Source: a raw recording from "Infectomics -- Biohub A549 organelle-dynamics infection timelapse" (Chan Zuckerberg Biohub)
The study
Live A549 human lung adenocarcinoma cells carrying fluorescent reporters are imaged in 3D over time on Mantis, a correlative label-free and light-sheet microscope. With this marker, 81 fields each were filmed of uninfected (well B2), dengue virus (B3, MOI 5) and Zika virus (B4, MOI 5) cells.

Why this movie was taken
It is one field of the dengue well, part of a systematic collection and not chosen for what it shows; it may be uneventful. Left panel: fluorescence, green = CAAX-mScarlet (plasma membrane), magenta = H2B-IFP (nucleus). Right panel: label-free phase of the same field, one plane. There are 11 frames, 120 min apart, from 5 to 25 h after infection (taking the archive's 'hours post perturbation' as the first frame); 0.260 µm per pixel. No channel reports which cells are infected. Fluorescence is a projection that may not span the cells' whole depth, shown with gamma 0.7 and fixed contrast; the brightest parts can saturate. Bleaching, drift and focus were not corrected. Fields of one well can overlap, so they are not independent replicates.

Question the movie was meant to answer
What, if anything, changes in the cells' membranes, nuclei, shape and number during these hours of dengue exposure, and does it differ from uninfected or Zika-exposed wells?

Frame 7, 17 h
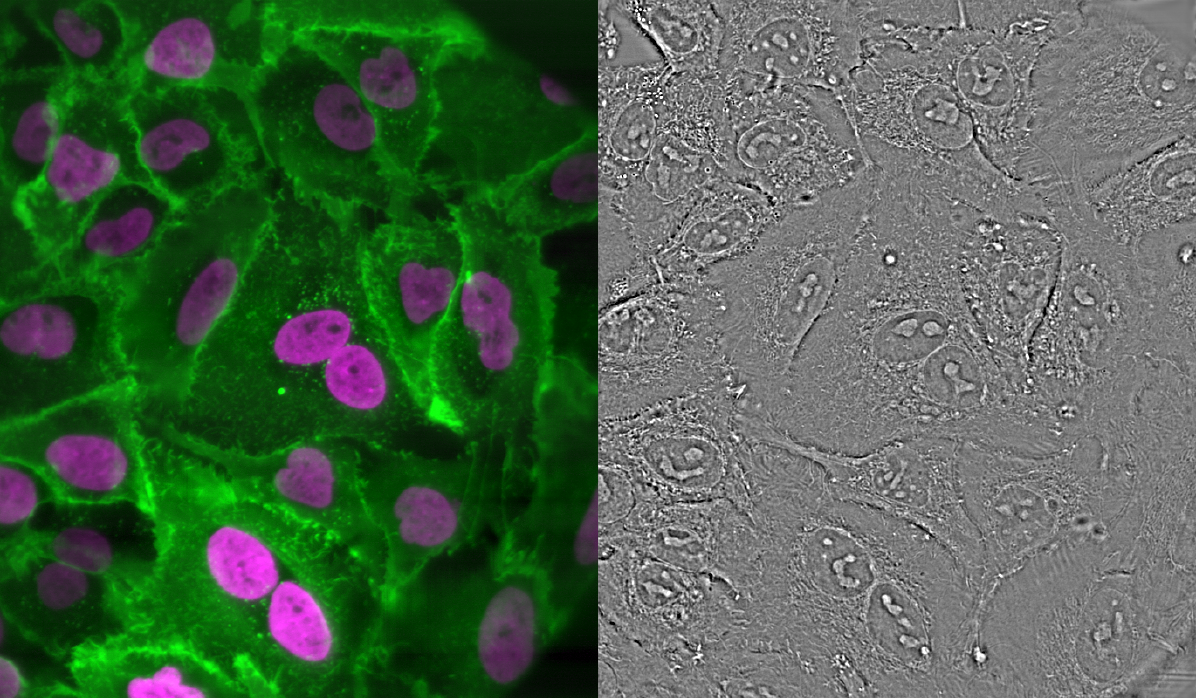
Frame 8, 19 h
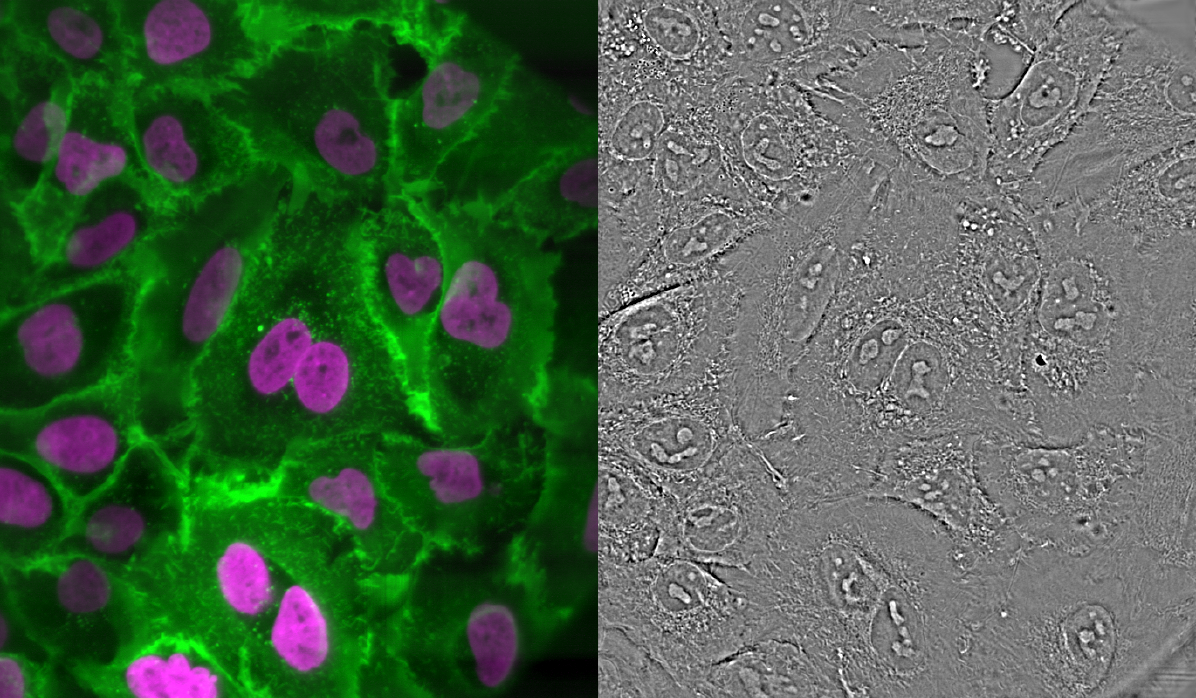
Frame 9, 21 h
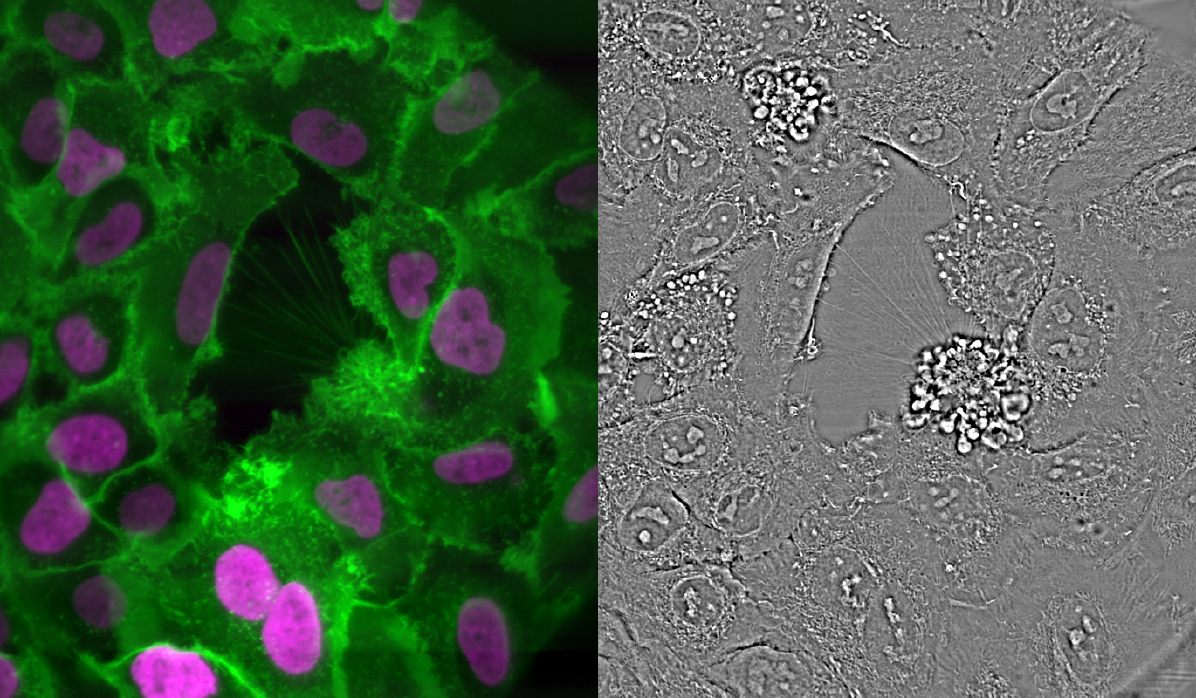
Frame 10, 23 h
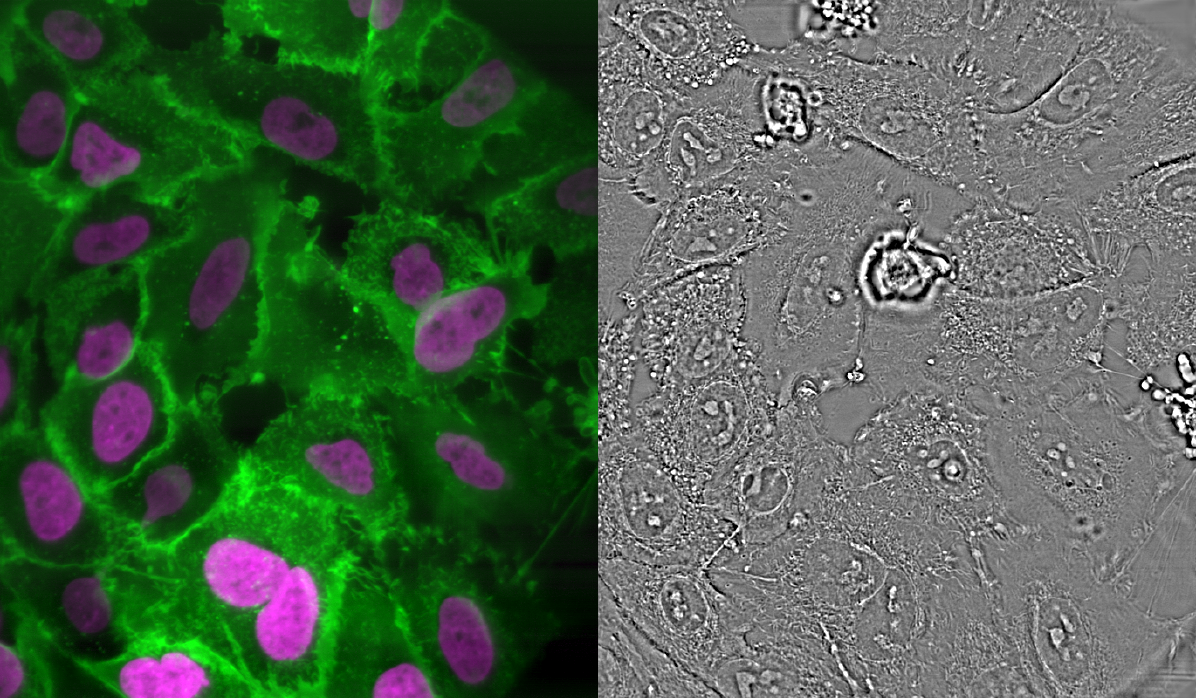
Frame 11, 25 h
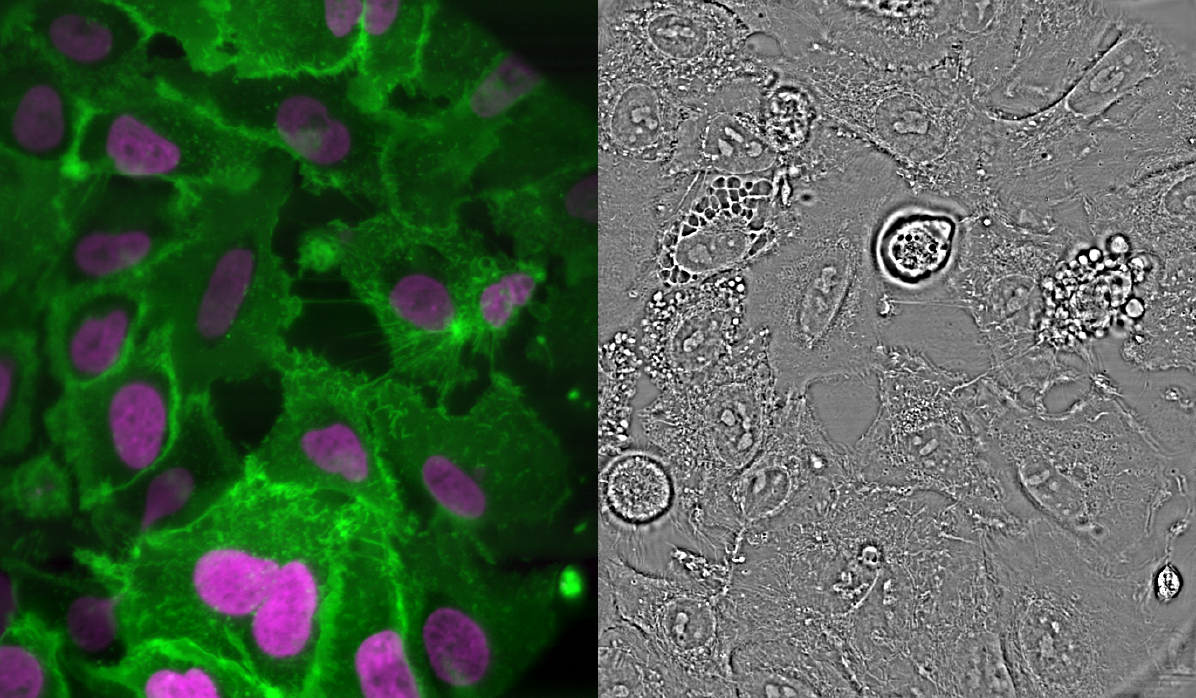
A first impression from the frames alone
Cell losses start abruptly after 19 h and fall close together in space and time. No cell visibly dies from 5 to 19 h. Two blebbing clusters then appear at 21 h, two more at 23 h and another at 25 h beside the first gap. A delayed, grouped onset could reflect synchronous infection at high MOI, a cytokine signal, loss of neighbour adhesion or accumulated light dose. The event count is too small to separate clustering from chance.

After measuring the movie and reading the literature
Dengue-exposed cells start dying after about 19 hours
In three of three dengue-exposed fields, lung cells were first clearly seen breaking up into blebs 19 to 21 hours after exposure, and in neither of two unexposed fields, but the few deaths were no closer together than chance would allow.

The claim that cell losses fall close together in space came out against when tested. The three losses traced to cells in this movie lie a mean 68 µm apart against 94 µm for random cells (P = 0.17), and adding edge events gives P = 0.16-0.21. In one other dengue field six bodies at 25 h average 106 µm apart against 88 µm for uniform points. With so few events a weak neighbour effect could be missed.

The delay is better supported. In 3 of 3 dengue fields, all from one well, clear blebbing bodies are first detected at 19 or 21 h; the one Zika field shows them at 19 and 25 h; 0 of 2 uninfected fields show any. In the main movie a large central cell with two bright nuclei has vanished from the nuclear channel at 21 h, leaving a gap crossed by retraction fibres and a blebbing body. A second cell is lost in the same interval. At 25 h a near neighbour of the gap has a shrunken, lobed nucleus among blebs. Two bodies at the field edges at 23 h cannot be traced, and corpses drift, so five is an upper count.

Some observations weaken the clean onset. A small refractile body lies over the central cell at 5-7 h and two granular bodies lie at the left edge at 11 h; a bead-like cluster appears at 13 h in a second dengue field and a small dark body at 15-17 h in the Zika field. None is identified. The detector was tuned after viewing and also hit debris in the Zika field. Phase is one plane and the projection may miss lifted cells, so a missing nucleus is not by itself proof of death.

The best explanation is ordinary delayed apoptosis-like death after virus exposure. Which cells are infected, whether replication is the cause and whether caspases act are untested. The two uninfected fields argue against light alone, but no vehicle control exists and each condition is one well.

The nearest paper opened already reports this in bulk: dengue at MOI 5 in A549, virus production peaking at 24 h and death prominent at 48 h (PMC3817122). Zika-infected A549 cells shrink and bleb (PMC7349056). What is left is the timing of first individual deaths in a few fields. Scoring all 81 fields per well, with overlaps merged, a vehicle control and an infection reporter would settle onset and grouping.

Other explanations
1. Vehicle, carry-over medium or a well effect instead of replication. Not excluded: no vehicle control and one well each. About 0.15.
2. Bystander death by a cytokine, or loss of adhesion to a dying neighbour (a spatial cascade). For: D lies near A's gap and breaks up 4 h later. Against: spacing no closer than random (P 0.16-0.27) and no clustering in the one other field tested. With 3-5 events this is unsupported, not refuted. About 0.07.
3. Background turnover that fell late by chance. Against: 0 detector hits in two uninfected fields; 5/30 against 0/60 gives Fisher P = 0.003 and 3/30 gives 0.035, but cells of one well are not independent and denominators are rounded. About 0.05.
4. Light dose alone. Against: no hits through 25 h in two uninfected fields. A light-virus interaction is possible. About 0.03.
5. Artefact of focus or floating debris. Against: fluorescence gaps and nuclear loss or change at A, B and D. Possible for the edge bodies at 23 h.
The first reader's cytokine, adhesion and synchrony ideas could not be tested: no inhibitor, infection reporter or reduced-light movie exists here.

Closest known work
Nearest: PMC3817122 (opened by keyword passages): dengue at MOI 5 in A549. Sub-G1 death 16.2 % at MOI 5; series at 16, 24, 48 and 72 h with virus production peaking at 24 h and death prominent at 48 h; more apoptosis when IFIT3 is knocked down. Same: cell line, MOI, virus and delayed death. Different: bulk endpoints. Left as new: only the sight of first individual deaths, clear at about 19-21 h in three fields of one well, and no detectable grouping.
PMC7349056 (opened by keyword): Zika in A549, shrinkage and blebbing typical of apoptosis, stronger without RIG-I; wild-type cells showed a 2-fold caspase rise at 4 days. Same morphology; different virus, dose and time.
PMC2045667 (opened by keyword): dengue triggers the unfolded protein response in A549; apoptosis discussed, no live imaging.
PMC9640912 (opened by keyword): live dengue reporter with 20-hour single-cell imaging; no passage on death found.
PMC3966871 (opened by keyword): dengue-2 proteome of A549; not death timing.
PMC6249643 (not opened; abstract): label-free imaging of cytopathic effects of other viruses.

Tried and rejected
The lower texture threshold picks up spreading edges and mitotic cells. The stricter detector finds the visible blebbing, but also hit rod-like debris in the Zika field at 11-13 h and an edge object at 7 h in the main movie, and it misses faded corpses (B3_000008 at 25 h). It gave no hit on granular or vacuolated cells in the uninfected fields, which I judged by eye not to be blebbing deaths. Nuclear counts are noisy (split nuclei, entry, division).
COULD THE PROCESSING PRODUCE IT? Phase is one plane, and the fluorescence projection may not span the cell depth. A lifted, rounded cell can leave the projection, so A's and B's missing nuclei alone do not prove death; deaths above the plane could be missed early or in controls. Frames are 2 h apart, so onset is known only to 2 h. No averaging over time was applied. The gaps and blebs are not explained by gamma or fixed contrast.
Not counted: a folder 'other2' was already in the sandbox, and two scripts ran on it. It overlaps the main field (shift about 223 px) and shows some of the same deaths; view_frames would not open it. It was not one of my five openings and is left out of counts and conclusions.
The 11/78 in a check is a rough by-eye total and is not relied on.

